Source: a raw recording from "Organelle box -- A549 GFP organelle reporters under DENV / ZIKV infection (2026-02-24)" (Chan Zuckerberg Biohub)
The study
Live A549 human lung adenocarcinoma cells, each well carrying one GFP-tagged organelle marker, were imaged in 3D every 6 h on a spinning-disk confocal, in two uninfected wells, one dengue-infected well and one Zika-infected well per marker.

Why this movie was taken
It is one of 9 fields of dengue well C5 with the RAB11A marker; companion fields show Zika (D5) and uninfected cells (A5, B5). Nobody chose it for what it shows. Left panel: GFP-RAB11A, a marker for recycling endosomes, as a maximum projection that may not span the whole cell depth, shown with gamma 0.7 and fixed contrast; the brightest parts can saturate. Right panel: label-free phase of the same field, one plane. No channel reports which cells are infected. Four frames, at 0, 6, 12 and 18 h after the first; filming began a few hours after virus was added, exact delay and dose not given. 0.352 µm per pixel. Cells can move, divide or detach unseen between frames. Bleaching, drift and focus are uncorrected; fields of one well may overlap and are not independent replicates.

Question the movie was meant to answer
Do the RAB11A signal and the cells' number, shape and phase appearance change over 18 h in a dengue-infected well, and does any change differ from uninfected or Zika wells?

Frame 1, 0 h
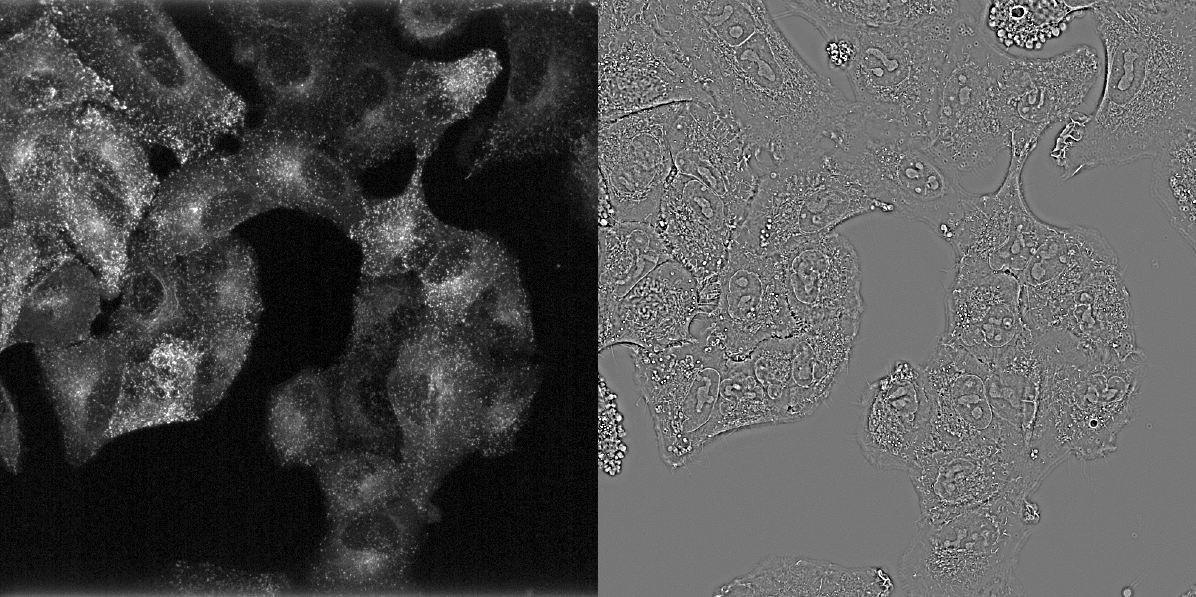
These A549 lung epithelial cells use RAB11A, a small GTPase, to send internalised receptors and membrane back to the surface. In its GTP-bound form, RAB11A sits on recycling endosomes and recruits effectors that link them to microtubule and actin motors. Many of these endosomes normally gather near the centrosome, while others shuttle to the cell edge. Dengue virus enters by endocytosis, escapes from acidic endosomes and replicates on ER membranes. In other infected cells, dengue virions co-purify with membranes carrying Rab11 and the transferrin receptor, and some progeny leave inside Rab11-positive vesicles (PMC7564011), so the test here is whether infection alters this compartment or the cells' survival.

At this first time point the recycling compartment has its ordinary layout: most cells hold many separate RAB11A puncta, often densest in a cluster beside the dark nucleus, probably around the centrosome. Puncta also reach free margins and fill the thin bridge joining two cell groups. One cell inside an island also carries RAB11A in fine curved filaments around its nucleus. A diffuse haze fits cytosolic or unresolved GFP-RAB11A, and brightness differs between neighbours, probably through expression level or cell thickness.

The cells are mostly flat and spread in cohesive islands covering roughly 70% of the field, with clear nuclei and nucleoli. A few rounded, coarsely granular bodies are probably dying cells. Nothing identifies infected cells, and virus was already present, so this is not a pre-infection baseline.

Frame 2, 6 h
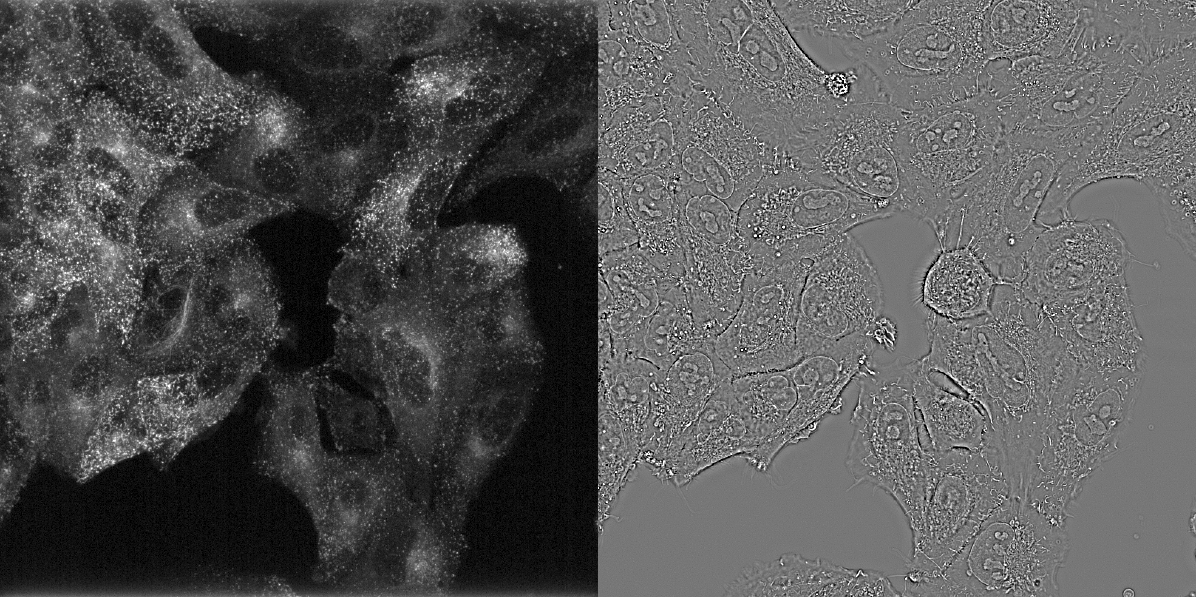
The A549 cells are spreading and moving together as a sheet while the RAB11A compartment keeps its ordinary layout, with no field-wide collapse. The islands have widened and partly closed the gaps between them, raising cell cover from roughly 70% to 80% of the field, which fits ordinary epithelial migration and growth, with probable division unseen. Puncta still fill the cells and clusters remain beside nuclei. In one strongly expressing cell at the free margin, the dense cluster has loosened as the cell broadened, so its endosomes now spread more evenly.

The cell with RAB11A filaments beside its nucleus, already present at 0 h, now holds them in a tighter, brighter arc. These are probably tubular endosomes or marker lying along bundled microtubules. A second cell, across the gap, has a more diffuse RAB11A crescent curving round its nucleus. Uninfected cells in this experiment show similar filaments, so they need not reflect dengue.

A cell at the gap has rounded up on retraction fibres, more likely for mitosis, since it is compact, still attached and unblebbed, than from early injury. Another, just below it, has pulled away from its neighbours and holds few puncta. Several earlier granular bodies have gone, probably detached.

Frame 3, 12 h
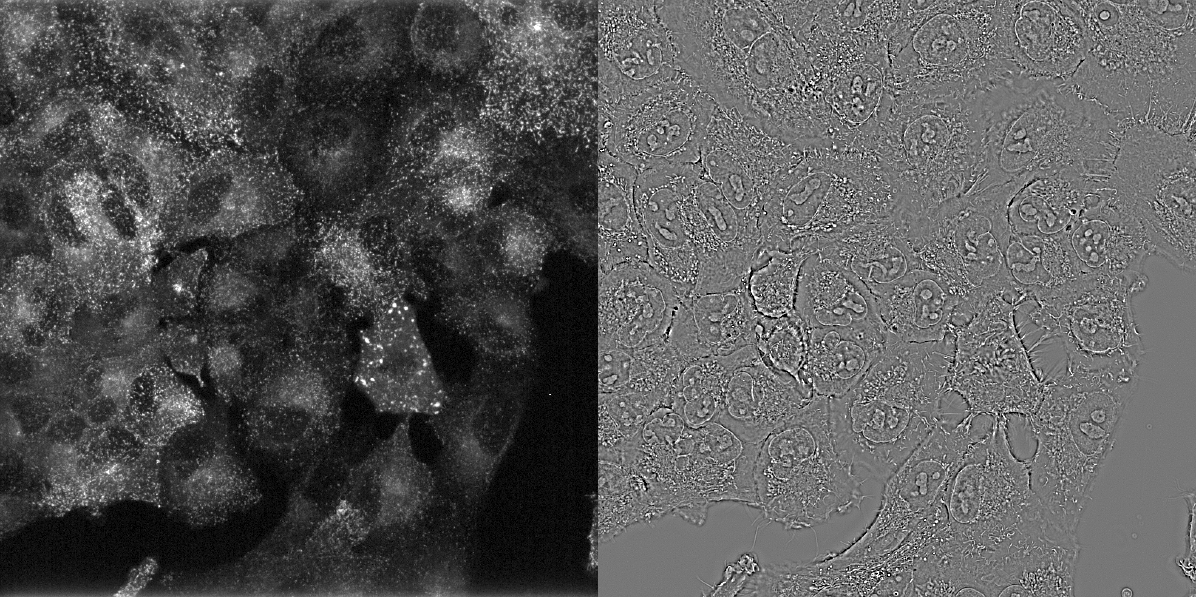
The epithelial sheet keeps closing while one cell reorganises its recycling compartment sharply. The central gap has filled with flat, nucleated cells, as expected from migration and spreading, possibly helped by division, and cells now cover about 90% of the field. Most cells keep fine RAB11A puncta and clusters beside the nucleus, so recycling endosomes have not collapsed across the field.

The exception is an angular cell within the newly joined sheet, where RAB11A now sits in about 20 very bright bodies, roughly 1–2 µm across and mostly near its edges, over a diffuse haze. Its border has pulled back on retraction fibres, and it shows no nuclear outline, only coarse material at its centre. This combination probably marks entry into mitosis: an uninfected cell in this experiment, rounded on retraction fibres with a chromosome-like central bar, also has RAB11A haze and bright bodies at its edge, and in other cell types Rab11 membranes gather in large peripheral bodies from prometaphase to telophase (PMC12852427). Early death, stress or infection remain possible for one unmarked cell.

The rounded cell at the gap is no longer recognisable. Two small, contracted cells with clefts around them now lie where the filament-bearing cell was at 6 h, and that cell is no longer recognisable either. Each holds one bright RAB11A spot, about 19 µm apart, probably at the centrosome, so they are probably its daughters soon after division. The rounded cell lay some 60 µm away across the gap, an unlikely parent.

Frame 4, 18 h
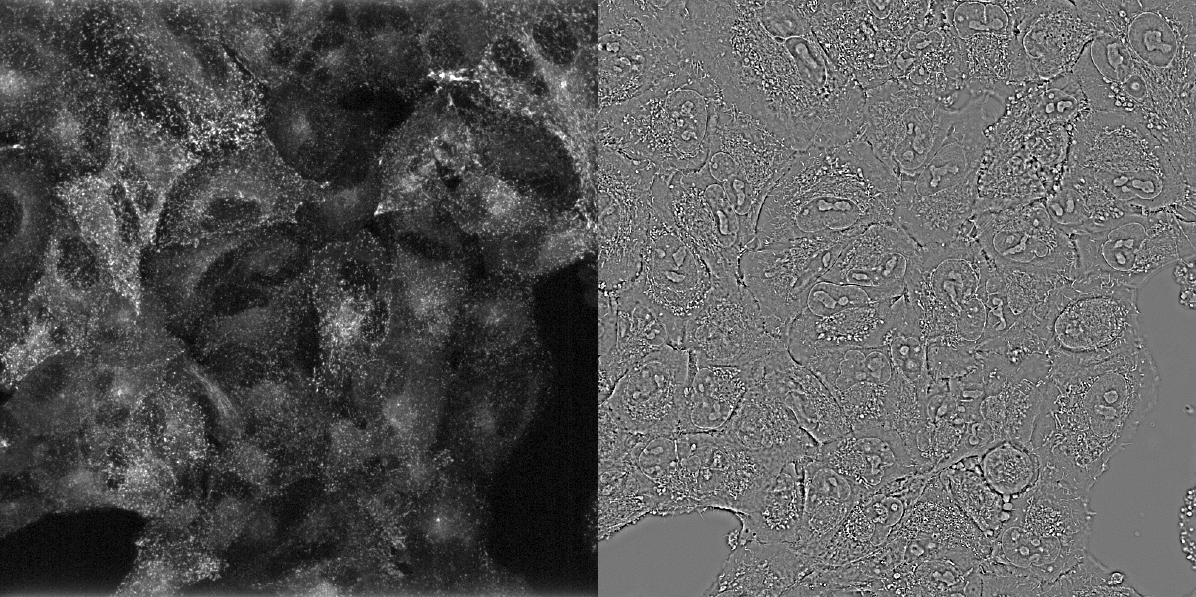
The sheet heals over its disturbed patches, covering about 93% of the field, while most cells keep their recycling endosomes. The angular cell with large RAB11A bodies is gone from its place, and flat, nucleated neighbours with fine puncta now occupy it. If it was in mitosis, its daughters may be among them, with their endosomes dispersed again; it could also have died and detached, or moved. The clefts around the two small contracted cells have also closed, consistent with daughters respreading or, less likely, with loss and replacement.

A different kind of disturbance appears elsewhere: a coarsely granular, angular cell higher in the sheet is edged with small blebs rather than retraction fibres. Its RAB11A lies in uneven patches around dark, marker-free holes, with bright points at its corners and without the earlier large bodies. Blebs and holes suggest injury or early death more than division, though overlapping neighbours blur its outline. A rounded cell with small blebs beside it lies near the free margin and could be dividing or dying.

RAB11A again lines a bundle of nearly parallel filaments, probably tubular endosomes along microtubules, in a cell about 20 µm from where the small pair lay. It may be a daughter of the earlier filament-bearing cell, but the 6 h step hides its identity. By 18 h, change remains scattered and cell-specific; attributing any to dengue needs infection markers.

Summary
RAB11A recycling endosomes return internalised receptors and membrane to the surface, moving on microtubules and actin between a store near the nucleus and the cell edge. At 0 h the A549 cells formed separate islands, with many fine RAB11A puncta, frequent clusters beside nuclei and puncta reaching free margins. By 6 h the islands had widened and started to merge. By 12 h the central gap was filled, and by 18 h a nearly continuous sheet remained open mainly at two lower margins; cell cover rose from about 72% to 81, 90 and 93% of the field. Migration and spreading probably drove this, with division contributing. Most cells kept fine puncta throughout, so the compartment did not collapse. Disturbance stayed local: a cell rounded at the gap at 6 h; at 12 h two small contracted cells, probably daughters, took the place of a filament-bearing cell, and an angular cell on retraction fibres held large RAB11A bodies; by 18 h these were no longer recognisable, and a blebbed, granular cell with patchy RAB11A appeared elsewhere. Much of this fits cell division, with some probable death, and neighbours or daughters respread over the gaps.

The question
The movie answers partly. Within this dengue well, cell cover rises clearly from 0 to 18 h, most cells stay flat with clear nuclei, and fine RAB11A puncta persist in every frame. Recognisable nuclei rise, by eye, from roughly 30 to 45, but immigration, division and loss cannot be separated at 6 h steps. Shape and marker change strongly only in scattered cells. Field-wide RAB11A intensity cannot be judged because expression varies between cells and bleaching and focus are uncorrected. As for other wells, a few companion fields offer only a rough comparison: cover also rises in two uninfected fields (54 to 80% and 63 to 98%), one Zika field (70 to 90%) and two other dengue fields (51 to 83% and 70 to 92%), and fine puncta persist in all. Filaments, rounding on retraction fibres, edge bodies and small cells with one bright spot also occur without virus. No dengue-specific change is evident, but with one well per virus, unmarked infection and 0 h already after virus addition, a subtle or rare one cannot be excluded.

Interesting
1. RAB11A gathers into large bodies near the edge of one retracting cell without a visible nuclear outline (12 h). Mitosis is the likeliest cause, since a dividing uninfected cell looks similar and mitotic peripheral bodies holding Rab11 are known in other cells (PMC12852427); fused or swollen endosomes under stress or infection remain possible. Confidence is moderate. A chromatin label and minute-scale imaging, with dengue NS3 or E staining and a death dye, would decide.

2. RAB11A lines curved filaments in one cell (0 and 6 h), and a bundle of filaments lies near its former place at 18 h, after two small probable daughters had appeared there at 12 h. These may be tubular endosomes on microtubules, or marker on bundled cytoskeleton, perhaps re-formed in a daughter. The filaments are clear and also occur in uninfected cells; their identity is a moderate-confidence guess and the lineage a low-confidence one. Tubulin and vimentin labels, brief nocodazole, antibody against native RAB11A and faster imaging would test it.

3. Some cells at free margins concentrate RAB11A in a protrusion or corner, away from the nucleus (0 and 6 h), as do cells in an uninfected field. This may be recycling of integrins and membrane toward the leading edge, though thicker cytoplasm or centrosome position could contribute. Confidence is low to moderate. Centrosome and integrin labels, a volume marker and dominant-negative RAB11A during gap closure would test this.

